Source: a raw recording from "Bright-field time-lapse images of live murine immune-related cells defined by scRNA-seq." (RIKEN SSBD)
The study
The depositors filmed single live mouse cells, then isolated each with an automated cell picker and profiled it by single-cell RNA sequencing, which assigned its type. One set covers three cell lines (T cell, leukemia, hematopoietic progenitor), the other primary blood CD4+ T, CD8+ T and B cells.

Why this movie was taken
It is one of many single-cell recordings pairing label-free images with a sequencing-defined type. This cell was typed as the hematopoietic progenitor line; the lines were imaged as a mixture (inferred from the file name). Greyscale bright field, inverted Nikon Ti2-E, 20x objective, one focal plane, no reporter: brightness is optical contrast and depends on focus. 30 frames, 1 min apart, 0 to 29 min. The field is a 32 x 32 µm crop, enlarged 4x (0.08 µm per pixel as shown), with fixed contrast and no frames dropped or averaged. The crop appears re-centred on the cell in each frame (inferred), so travel cannot be measured. No treatment or control is recorded; medium, temperature and substrate are unknown. The movie was not chosen for any event.

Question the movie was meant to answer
No specific question is stated; what can be seen of the cell's outline, size and internal texture over 29 min, and do they change?

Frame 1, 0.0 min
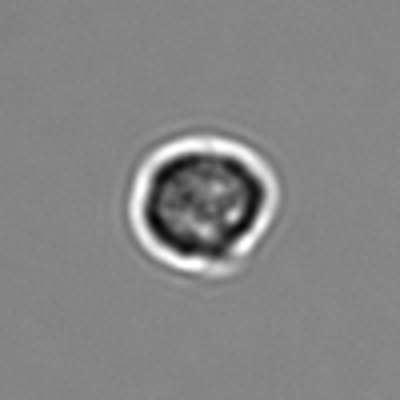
A single mouse hematopoietic progenitor-line cell sits here as a nearly round suspension cell, about 9 µm across (9.4 by 8.4 µm) if its edge lies between the dark rim and the bright halo. In blood progenitors generally, a large nucleus fills most of the cell, wrapped in a thin layer of cytoplasm with mitochondria and vesicles. Beneath the membrane, a contractile actin-myosin cortex pulls the surface toward a sphere, and local weakening of the cortex or actin-driven pushing lets the surface bulge.

The cell looks intact: its boundary refracts light sharply almost all round, and its interior is mottled rather than flat, as expected of organelles and chromatin in a cell that has kept its contents. No nuclear envelope can be traced, so I can't assign the grains; the two brightest spots, close to one side, may be vesicles or lipid droplets. Near them the outline departs from a circle: the halo breaks and a small, low-contrast bulge stands out from a flattened flank, probably a bleb or short protrusion, though attached debris or a tilted edge could look alike. There is no cleavage furrow.

No stimulus is recorded, so whatever the cell does next has no known trigger: the question is whether this bulge retracts, grows or moves, and whether size and texture hold over 29 minutes.

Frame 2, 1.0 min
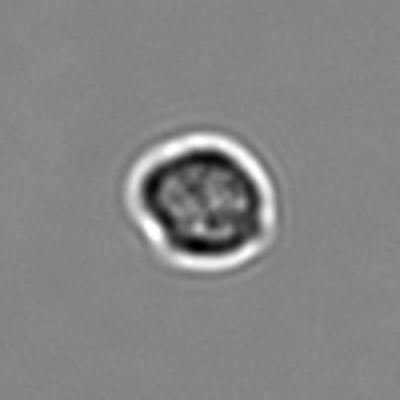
The cell has remodelled its surface within a minute while keeping about the same projected area, so it has changed shape without obvious swelling or shrinkage. The bulge has gone from its original site, where the cell edge is now smooth and continuous. A blunt corner with a weaker halo has appeared roughly 45° around the rim. The body has lengthened by more than 1 µm along the axis through that corner and narrowed across it, and a flank on the far side of the old bulge site has flattened, with a second faint spot in the halo beside it.

One reading is that the cortex pulled the first bulge back while the surface yielded elsewhere; blebs in other cells grow in about 10-30 s and retract over 1-2 min [PMC4632591], so a small one could come and go between frames. The other is that the whole loosely held cell rolled, carrying one bulge around. The grains fit that poorly: their pattern best matches the earlier one turned by about 35° in the direction opposite to the bulge's shift, although grains can't be identified one by one. A moving or vanishing bulge, together with the reshaped body, also makes a tilted edge or passive debris a less satisfying explanation.

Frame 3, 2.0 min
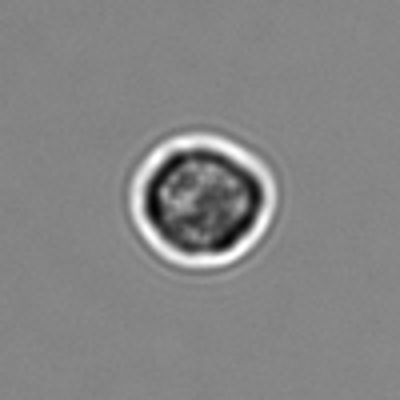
The cell has drawn in its low-contrast corner and rounded up within another minute, probably because cortical tension evened out the surface again. The flattened flank has filled out, and the bright halo now runs unbroken around the cell. Overall diameter is nearly unchanged, so this again looks like a change of shape rather than of volume.

The surface is not quite spherical: a broad, blunt shoulder lies a little farther around the rim from the lost corner, between two flatter stretches. The shoulder has a strong dark rim and full halo, unlike the faint corner, so it may be gentle cortical deformation rather than the same protrusion carried along. The two brightest grains can no longer be followed, and the mottling has a new pattern; organelles may have moved, or the cell may have tumbled or shifted in focus. Tumbling could also hide a bulge above or below the focal plane, so retraction is likely but unproven.

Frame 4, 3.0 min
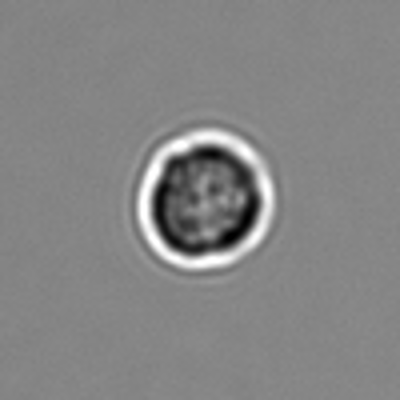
The cell has pulled in its broad shoulder and reshaped toward a rounder outline, probably through continued cortical tension with its volume roughly conserved. It has shortened along the shoulder's axis and lengthened slightly across it, so its projected area is little changed.

The surface hasn't simply relaxed: about a third of the way round from the former shoulder, a shallow dent now separates a small, weakly rimmed corner from the neighbouring rounded edge. The cortex may be contracting locally at the dent, or the membrane may be starting to bulge beside it; one frame can't tell which.

Simple in-plane rolling explains this minute poorly, because a thick dark stretch of rim and the slight dent beside it keep almost the same place while the rest of the outline changes. Inside, bright grains remain near those stretches, but the central mottling has rearranged and two small dark spots stand out. Organelle movement or a small focus shift could do this.

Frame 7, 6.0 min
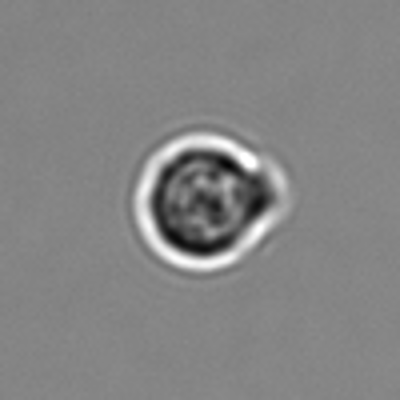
The cell has pushed out its largest protrusion so far, probably by cytoplasm flowing or actin pushing into a patch of surface where cortical tension no longer holds. The small corner seen at 3 min smoothed away instead of growing. A low-contrast bulge appeared by 4 min on nearly the opposite flank, beside the former thick dark rim. It persisted through 5 min and by 6 min was a blunt cone reaching roughly 1.5 µm beyond the rounded body.

Its apparent site drifted about 30° around the rim; the internal grains show no sign of turning the same way, so sideways spread of the bulge is likelier than in-plane rolling. Growth over two minutes is slow for a single bleb, which in other cells expands in about 10-30 s [PMC4632591], and suggests sustained pushing or repeated blebbing. The sharp notch at one shoulder suggests a constricted base. The protrusion lacks the body's bright grains, suggesting organelles mostly stay behind, and its weak halo fits a thinner or out-of-focus tip. The remaining body is round, with no clear change in overall size.

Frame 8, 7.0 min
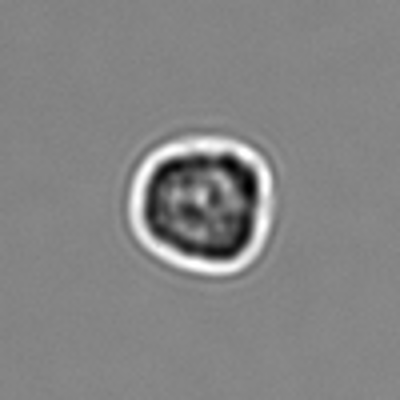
The cell has lost its conical protrusion from the visible outline within one minute, after about two minutes of visible growth. It probably rebuilt an actin-myosin cortex under that patch and pulled the contents back, as retracting blebs do in other cells. The flank there is now nearly flat and the constricted notch has opened out. A gap in the dark rim and a slightly weak halo near the former tip may be a remnant, while the thick dark rim beside it could be folded or thickened surface. Tumbling the protrusion out of focus could look similar.

The cell did not return to a sphere. The previously round body is now angular, with a long flattened flank opposite the notch side and a blunt corner next to it, so tension is probably uneven around the whole cortex. Body size is about the same, arguing against marked swelling or shrinkage. The internal grains have rearranged too, which fits cytoplasmic flow, rotation or a focus change.

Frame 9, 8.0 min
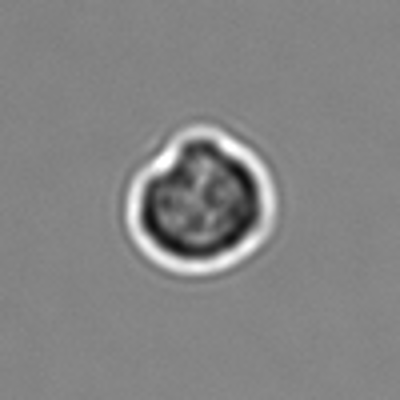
The cell has pushed out a new blunt bulge within a minute, roughly a quarter of the way round from the site of the lost cone. A stretch of surface there has probably weakened or is being driven out by actin, while the cortex pinches beside it: a sharp dent marks one shoulder, and the other side slopes away more gently. The dent makes the bulge, which rises only about 1 µm, look more prominent.

Unlike the 6 min cone, this bulge has grainy material reaching into its base, and a pale streak leads toward it from the cell centre, perhaps cytoplasm or organelles moving in. Meanwhile the long flattened flank has rounded out, so the cell has redistributed its contents with little apparent change in overall size.

A weak-halo corner remains near the old cone's site, which argues against a simple in-plane roll. Tumbling could still have brought a hidden protrusion into view.

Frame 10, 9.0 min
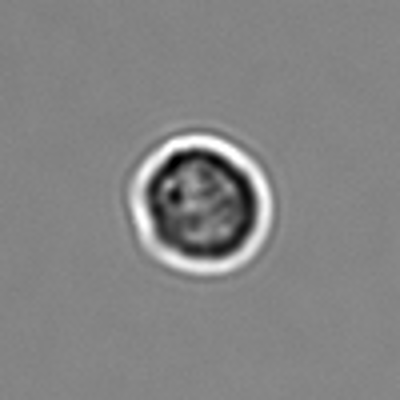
The cell has taken back its blunt bulge within a minute and rounded up, probably because actin-myosin tension recovered over that patch and pushed the contents back into the body. The sharp dent has filled out and now carries one of the thickest dark stretches of rim, perhaps surface gathered as the bulge collapsed. The weak-halo corner near the old cone's site has smoothed too. The projected outline is slightly smaller, which fits loss of the bulge and perhaps a taller, rounder cell; a real volume loss can't be inferred from one plane.

The surface is still uneven: on the flank away from the lost bulge, the rim is weak and grey at a low corner, possibly another protrusion starting or one tilted out of focus.

Inside, the pale streak is gone and a compact dark spot beside a bright grain stands out, near a fainter spot seen a minute ago. It may be the same vesicle or granule coming into focus, so tumbling remains possible.

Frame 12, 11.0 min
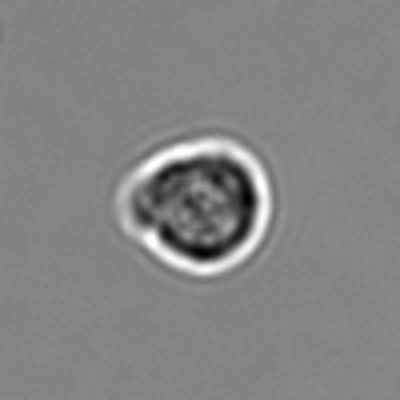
The cell has launched another large bulge, probably because a patch of cortex weakened or detached and internal pressure, perhaps helped by actin, drove cytoplasm out. The low grey corner seen at 9 min was not its start: by 10 min that flank had straightened and the cell was angular but without a protrusion. The new bulge then arose within one minute, roughly 40° around the rim, beside a thick dark stretch of rim, and now reaches about 1.5 µm beyond the body.

As at 8 min, one shoulder is sharply notched while the other slopes smoothly into the body, suggesting uneven constriction at the base. A patchy dark boundary still partly separates the bulge from the body; this could be old cortex left behind, as in blebs of other cells, or an organelle at the base. Some dark material lies inside the bulge.

The opposite flank keeps its rounded, sharp edge, so the deformation is mainly local. The compact dark spot was already lost by 10 min, and tumbling could still have contributed.

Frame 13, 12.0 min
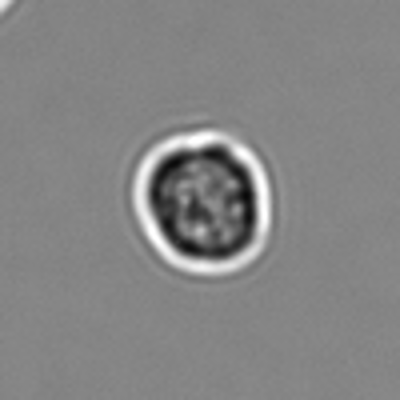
The cell has withdrawn its large bulge within a minute, probably because actin-myosin rebuilt beneath that membrane and tension drove the contents back. Its former site is now smoothly curved with a continuous dark rim, and the notched shoulder has become a nearly straight flank. The cell has shortened by roughly 1.4 µm along the bulge's axis and lengthened by about 0.8 µm across it, with almost the same projected area, so contents were probably redistributed without obvious volume loss.

About a third of the way round the rim, the cell now raises a low knob between two shallow dents. Its dark rim is thick, unlike that of the pale, broad bulge, but its halo dims over the far shoulder, so it could be a new local outpouching, buckled cortex or a slightly out-of-focus edge; rotation could also have brought an existing one into view. Inside, a darker central patch and two bright grains have become distinct, through organelle movement, tumbling or focus change.

The curved edge of what is probably another cell has entered the field's corner, still well separated, so contact can't explain this reshaping.

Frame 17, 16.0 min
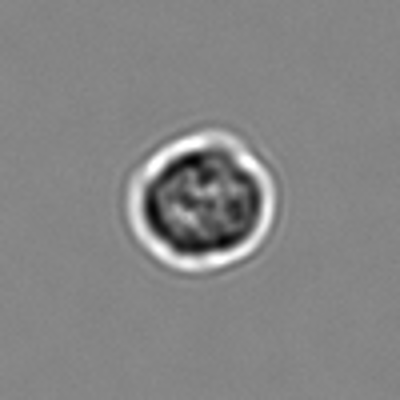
The cell has gone through another full cycle of bulging and recovery, probably by local weakening and rebuilding of its actin-myosin cortex. The 12 min knob smoothed away within a minute, while a nearby patch of rim turned pale beside a sharp notch. That patch darkened and shrank to a small corner by 14 min. A grainy bulge then rose within the next minute, perhaps 50° farther round, reaching about 1.5 µm beyond the body with a dark boundary partly across its base. By 16 min it had been withdrawn or turned out of view.

Two bright internal regions at 16 min lie within about 1 µm of similar ones at 15 min, which is compatible with retraction in place, but the grain pattern as a whole has changed too much to rule out tumbling. The cell already shows another low, weak-haloed rise between dents, about a quarter turn away, so the unstable site keeps changing rather than marking one stable front. Its projected size holds roughly steady and its rim stays sharp, fitting reversible blebbing rather than progressive swelling or breakup.

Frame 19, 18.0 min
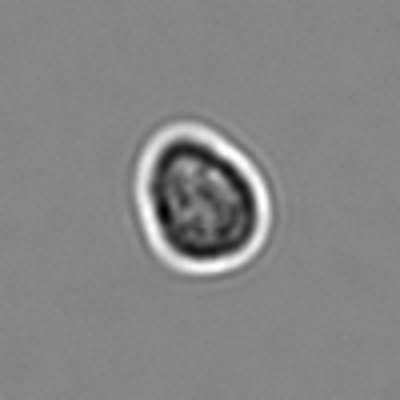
The cell has first recovered a nearly round shape and then, within one minute, drawn itself out into an egg, so deformation now involves the whole body rather than a small patch. The low rise seen at 16 min had smoothed away by 17 min, leaving shallow dents and a faint-haloed corner nearby. By 18 min the cell had extended its narrow end at about that corner, becoming roughly 1-1.5 µm longer and about 1 µm narrower, so a large volume change need not be invoked.

Unlike the pale bulges, this end has a continuous dark rim, and bright grains lie inside it. The cortex is probably intact there, with contraction along the flanks squeezing contents forward, or an earlier bulge may have gained new cortex and broadened. One flank is slightly concave, but no cleavage furrow crosses the cell. Brief polarisation is possible, though travel can't be checked; an already elongated cell tipping into view could look similar.

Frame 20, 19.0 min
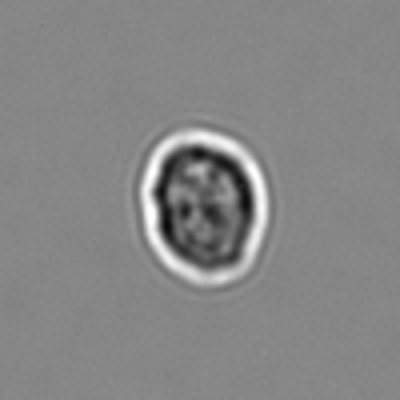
The cell stays elongated but has largely reversed its egg shape within a minute. Its former narrow end has broadened, and the concave flank beside it has filled out. The opposite, formerly broad end now tapers to a blunt tip with a small corner. Length and width are about the same, so the cell has probably shifted its contents from one end toward the other without much volume change.

The new tip has a thinner, greyer rim than the old narrow end, so its cortex may be weaker and yielding, although a tilted or out-of-focus edge could look similar. A small, sharp dent has also appeared on one flank, probably a local contraction or fold.

A bright region near the old narrow end and two dark spots near the centre keep similar places, if they are the same structures, which makes wholesale tumbling less likely. The quick reversal also weakens the idea that the 18 min shape marked a stable front.

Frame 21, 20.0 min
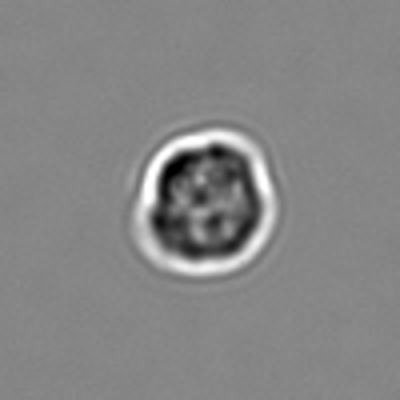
The cell has ended its elongated phase within a minute, shortening by about 1 µm and widening by about 1 µm across, as expected if cortical tension redistributed its contents without a large volume change. The blunt tip that looked ready to yield at 19 min has instead flattened and regained a dark rim, so its grey edge did not foretell a bulge there.

The new weak spot is on the flank, next to the site of the earlier sharp dent. A low, broad bulge with a faint halo now rises there, stepping out abruptly where the thick dark rim ends. Local contraction at the dent may have helped push cytoplasm into weaker neighbouring cortex. Dark, grainy material reaches into the bulge, so it isn't just clear fluid.

Two dark internal spots are again visible, but differently arranged; if they are the same pair, organelles moved or the cell partly rotated, so a bulge tipped into view can't be excluded.

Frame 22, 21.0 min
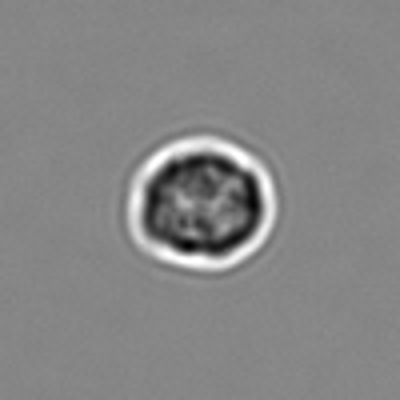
The cell has absorbed its low flank bulge within a minute and settled into a wider, more evenly rimmed shape, probably as actin-myosin cortex formed under the bulge and tension levelled the surface beside it. The abrupt step at its shoulder is gone, and a continuous dark rim with a fuller halo now runs along that flank.

The bulge may not simply have been pulled back: the cell has widened by roughly 0.7 µm across this axis and shortened by about 1 µm along the other. Neighbouring surface could have moved outward to meet the bulge, merging it into the body with little volume change.

Tension still looks uneven. The thick dark rim beside the former bulge has thinned, while dark stretches now mark the opposite flank and one flattened side. A small step near the opposite flank could be a new fold or weak site, but no distinct bulge rises there. The internal grains are again rearranged, so partial rotation or a focus change remains possible.

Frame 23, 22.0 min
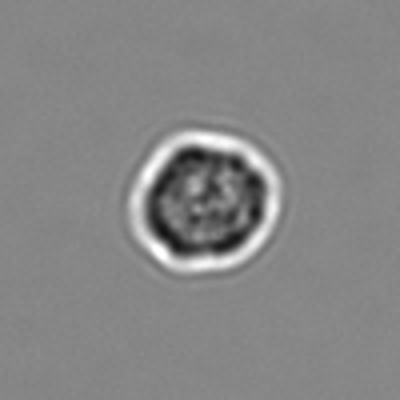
The cell has evened itself out rather than launched a new bulge, probably because its actin-myosin cortex now carries a patchwork of small tension differences instead of one clear weak site. The side that was flattened a minute ago has pushed out into a blunt, dark-rimmed corner, and the surface across from it has moved out by a similar amount. The cell is about 0.7 µm taller across that axis with its width nearly unchanged. The projected area is about 7% larger, which could reflect a flatter cell or a focus difference, so I would not call it swelling.

The surface is now polygonal, with short straight flanks between shallow dents. The small step seen at 21 min is probably the dent still present nearby; it has not given rise to a bulge, which fits a fold or local contraction better than yielding cortex. The formerly continuous dark rim on that side has broken into separate dark patches, perhaps puckered membrane or uneven cortex, though tilt of the edge could do the same. The internal grains have rearranged again, so partial rotation remains possible.

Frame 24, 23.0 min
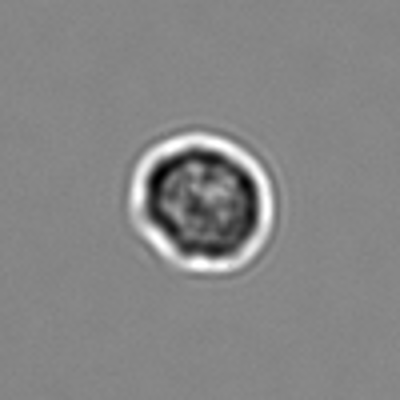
The cell has smoothed one side while tightening another, probably as actin-myosin tension evened out in one region and rose locally elsewhere. Where the rim had broken into dark patches between small dents, it is again continuous and gently curved, so that puckering was short-lived and didn't lead to a bulge. The former straight flank beside the blunt corner has filled out into a thick-rimmed shoulder.

Next to that shoulder, a flank that was rounded a minute ago is now straight to slightly concave, perhaps from local contraction. The halo fades at the corner where this flank begins; this could be yielding cortex or a small out-of-focus protrusion, but earlier grey corners often smoothed away without growing.

The cell is roughly 0.6 µm narrower and hardly any shorter, so last minute's slightly larger outline has reversed, which supports not calling it swelling. The grains have rearranged again, with a darker patch near the centre, so partial rotation or a focus change remains possible.

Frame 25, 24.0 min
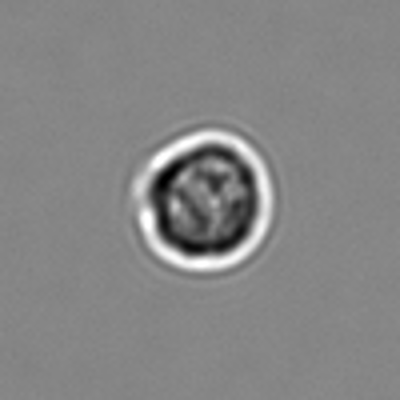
The cell has shifted its uneven tension around the rim rather than fully relaxing. The straight-to-concave flank of a minute ago has filled out into a smooth curve with a continuous dark rim, so the contraction there was probably brief. The thick-rimmed shoulder on the other side of the faint corner has in turn flattened, perhaps because cortex contracted there or because cytoplasm was drawn into the recovering flank.

The faint corner has not simply smoothed away: a pale, low-contrast break in the halo now lies about 25° farther round, beside the darkest stretch of rim. It could be one weak site spreading sideways, a new small bleb, or a protrusion mostly out of focus. In-plane rolling alone fits poorly, because dark rim stretches on both sides hold nearly the same places.

Overall size is about the same. A dark wedge and two bright grains now stand out inside, but organelle movement and a focus change remain indistinguishable.

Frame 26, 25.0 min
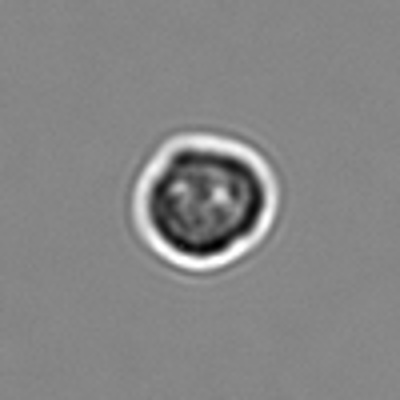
The cell has closed or lost its weak spot and shifted its shape again, probably as actin-myosin cortex re-formed there and tension rose elsewhere. The pale break in the halo is gone: that flank is now rounded with a continuous halo, so any small bleb there was withdrawn, absorbed or turned out of view rather than growing. The flattened shoulder beside it has pushed out into a low, blunt corner with a slight step at its base. Nearly opposite, a formerly smooth flank now carries a sharp dent, probably a local contraction or fold.

The cell is roughly 0.4 µm wider and about as much shorter, which fits redistribution of its contents without clear volume change.

If the two bright grains are the same pair, both have shifted toward the side bearing the corner, one by about 1.6 µm and the other by about 0.7 µm, keeping their spacing while the pair turned by about 15-20°. Cytoplasmic flow could carry them, but a shared shift and turn also fits the cell tilting or partly rolling, so some of this reshaping may be a changed view.

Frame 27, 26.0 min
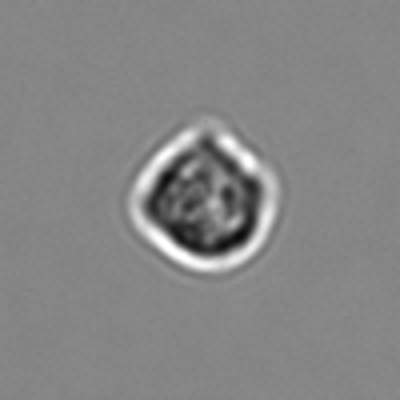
The cell has pushed out a pointed tip within a minute, giving the body a teardrop shape. The tip reaches about 1-1.5 µm beyond the former edge, with a dark core under a nearly absent halo. The two flanks leading to it are almost straight, unlike the rounded front expected of a simple pressure-driven bleb. Local actin pushing or an attachment tenting the surface could help, although tightening flanks squeezing contents into a weak spot would also fit. A second faint-haloed corner, with a step beside it, suggests another yielding site or an out-of-focus edge.

Elsewhere, the low corner of 25 min has merged into a straight flank, and the sharp dent has filled out, so that contraction was brief. Width is little changed.

The two bright grains, if the same, keep their spacing but have turned by about 40°, roughly the shift from the old corner to the new tip. Partial rolling is therefore plausible, but it doesn't explain the lost dent or sharper tip.

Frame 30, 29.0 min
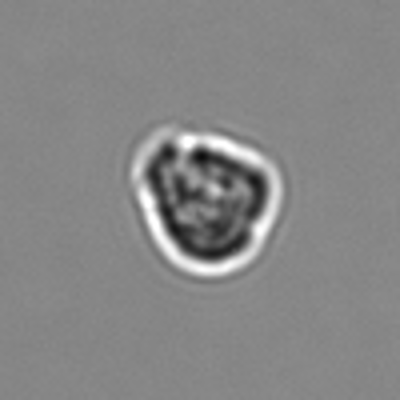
The cell has protruded, recovered and bulged again, probably as its actin-myosin cortex regained tension at one site and yielded at another. The pointed tip shrank to a blunt nub by 27 min while the internal grains held nearly the same places, which makes real retraction likelier than rolling for that minute. By 28 min the nub was gone from its site, leaving a compact, nearly round cell.

At 28 min a faint gap in the halo opened about 60° from the old tip. The grain pattern from 27 to 28 min best matches a turn of about that size in the same direction, though weakly, so the gap may be either a new weak site or the old one carried round as the cell rolled. Within a minute a low-contrast bulge stood near that gap, pinched by a sharp notch, with granular material reaching into its base. It reaches about 2 µm beyond the rest of the body, the tallest so far. Unlike many earlier grey corners, this one did foreshadow a bulge. A second dent, nearly opposite, and straightened flanks suggest contraction elsewhere, perhaps helping drive contents outward.

Over 29 minutes, the outline and internal texture kept changing while projected area stayed within about 7% of its average, without visible division or breakup. This favours reversible, blebbing-like remodelling with no lasting front, although focus and partial rotation still limit what the internal grains can tell us.

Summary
This mouse hematopoietic progenitor-line cell behaves as a soft body under a contractile surface. From other work, an actin-myosin cortex rounds such cells, and bulges form where the membrane detaches or the cortex weakens, or where actin pushes outward. The movie shows the shape changes but not these molecules.

The small bulge at 0 min was gone from its site by 1 min. A larger protrusion grew from 4 min to a cone about 1.5 µm long at 6 min, then left the outline by 7 min. Further bulges peaked at 8, 11 and 15 min, each gone within about a minute. Blebs in other cells grow in 10-30 s and retract over 1-2 min [PMC4632591], so one-minute frames can miss whole steps. From 18 to 19 min the whole cell lengthened and its tapered end switched sides; by 20 min it had shortened. From 21 to 25 min the changes were mostly low corners, dents and flattened flanks. A pointed tip appeared at 26 min, shrank in place by 27 min and was gone from its site by 28 min. The tallest bulge, about 2 µm and notched, stood out at 29 min. The cell probably weakened and rebuilt its cortex at successive sites, though rolling may have shifted some of them, notably from 25 to 26 and 27 to 28 min.

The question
The movie answers this partly. The outline clearly changes: compare the small bulge at 0 min, the flattened flanks at 7 min, the low rise at 16 min, the polygonal edge at 22 min and the notched bulge at 29 min. Overall size shows no lasting trend; the cell stays roughly 9 µm across between dark rim and halo (equivalent diameter 8.6-9.2 µm), with brief changes of about 1-1.5 µm along individual axes. One plane cannot establish constant volume. The internal texture stays mottled but its pattern changes: in most one-minute steps it is no more like the previous frame than frames five or more minutes apart, even allowing for rotation. Whether organelles moved, the cell tumbled or focus shifted remains mostly unresolved. The cell neither divides nor breaks up. With no treatment or control, the cause of the reshaping cannot be judged. Other cells in the dataset, including a T-line cell, also bulge, and other progenitor-line cells range from gently uneven to strongly lobed, so this behaviour is not a signature of the line.

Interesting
1. Bulges arise at changing sites, often beside a sharp notch (6, 8, 11, 29 min). Local contraction may drive cytoplasm into weaker neighbouring cortex; alternatively, a dent may itself favour detachment, since migrating Dictyostelium cells bleb preferentially from concave regions [PMC5532237]. I am confident of the notches but not the cause. Imaging labelled F-actin and myosin in 3D every 1-2 seconds, with and without a myosin inhibitor, would test this and expose rotation.

2. A patchy dark boundary partly crosses the base of the bulges at 11 and 15 min. It could be old cortex left behind as membrane detaches, as the F-actin scar in Dictyostelium blebs [PMC5532237], or an organelle lodged there. Confidence is low. Membrane and F-actin markers imaged together would distinguish these.

3. The cell elongates as a whole at 18 min, its taper switches ends at 19 min, and it shortens by 20 min. This could be a failed attempt to polarise, or a swing in cortical tension. The shape change is fairly clear, but its meaning is not. Tracking uncropped, lightly anchored cells with a myosin reporter would show whether myosin switches ends and whether elongation precedes movement.

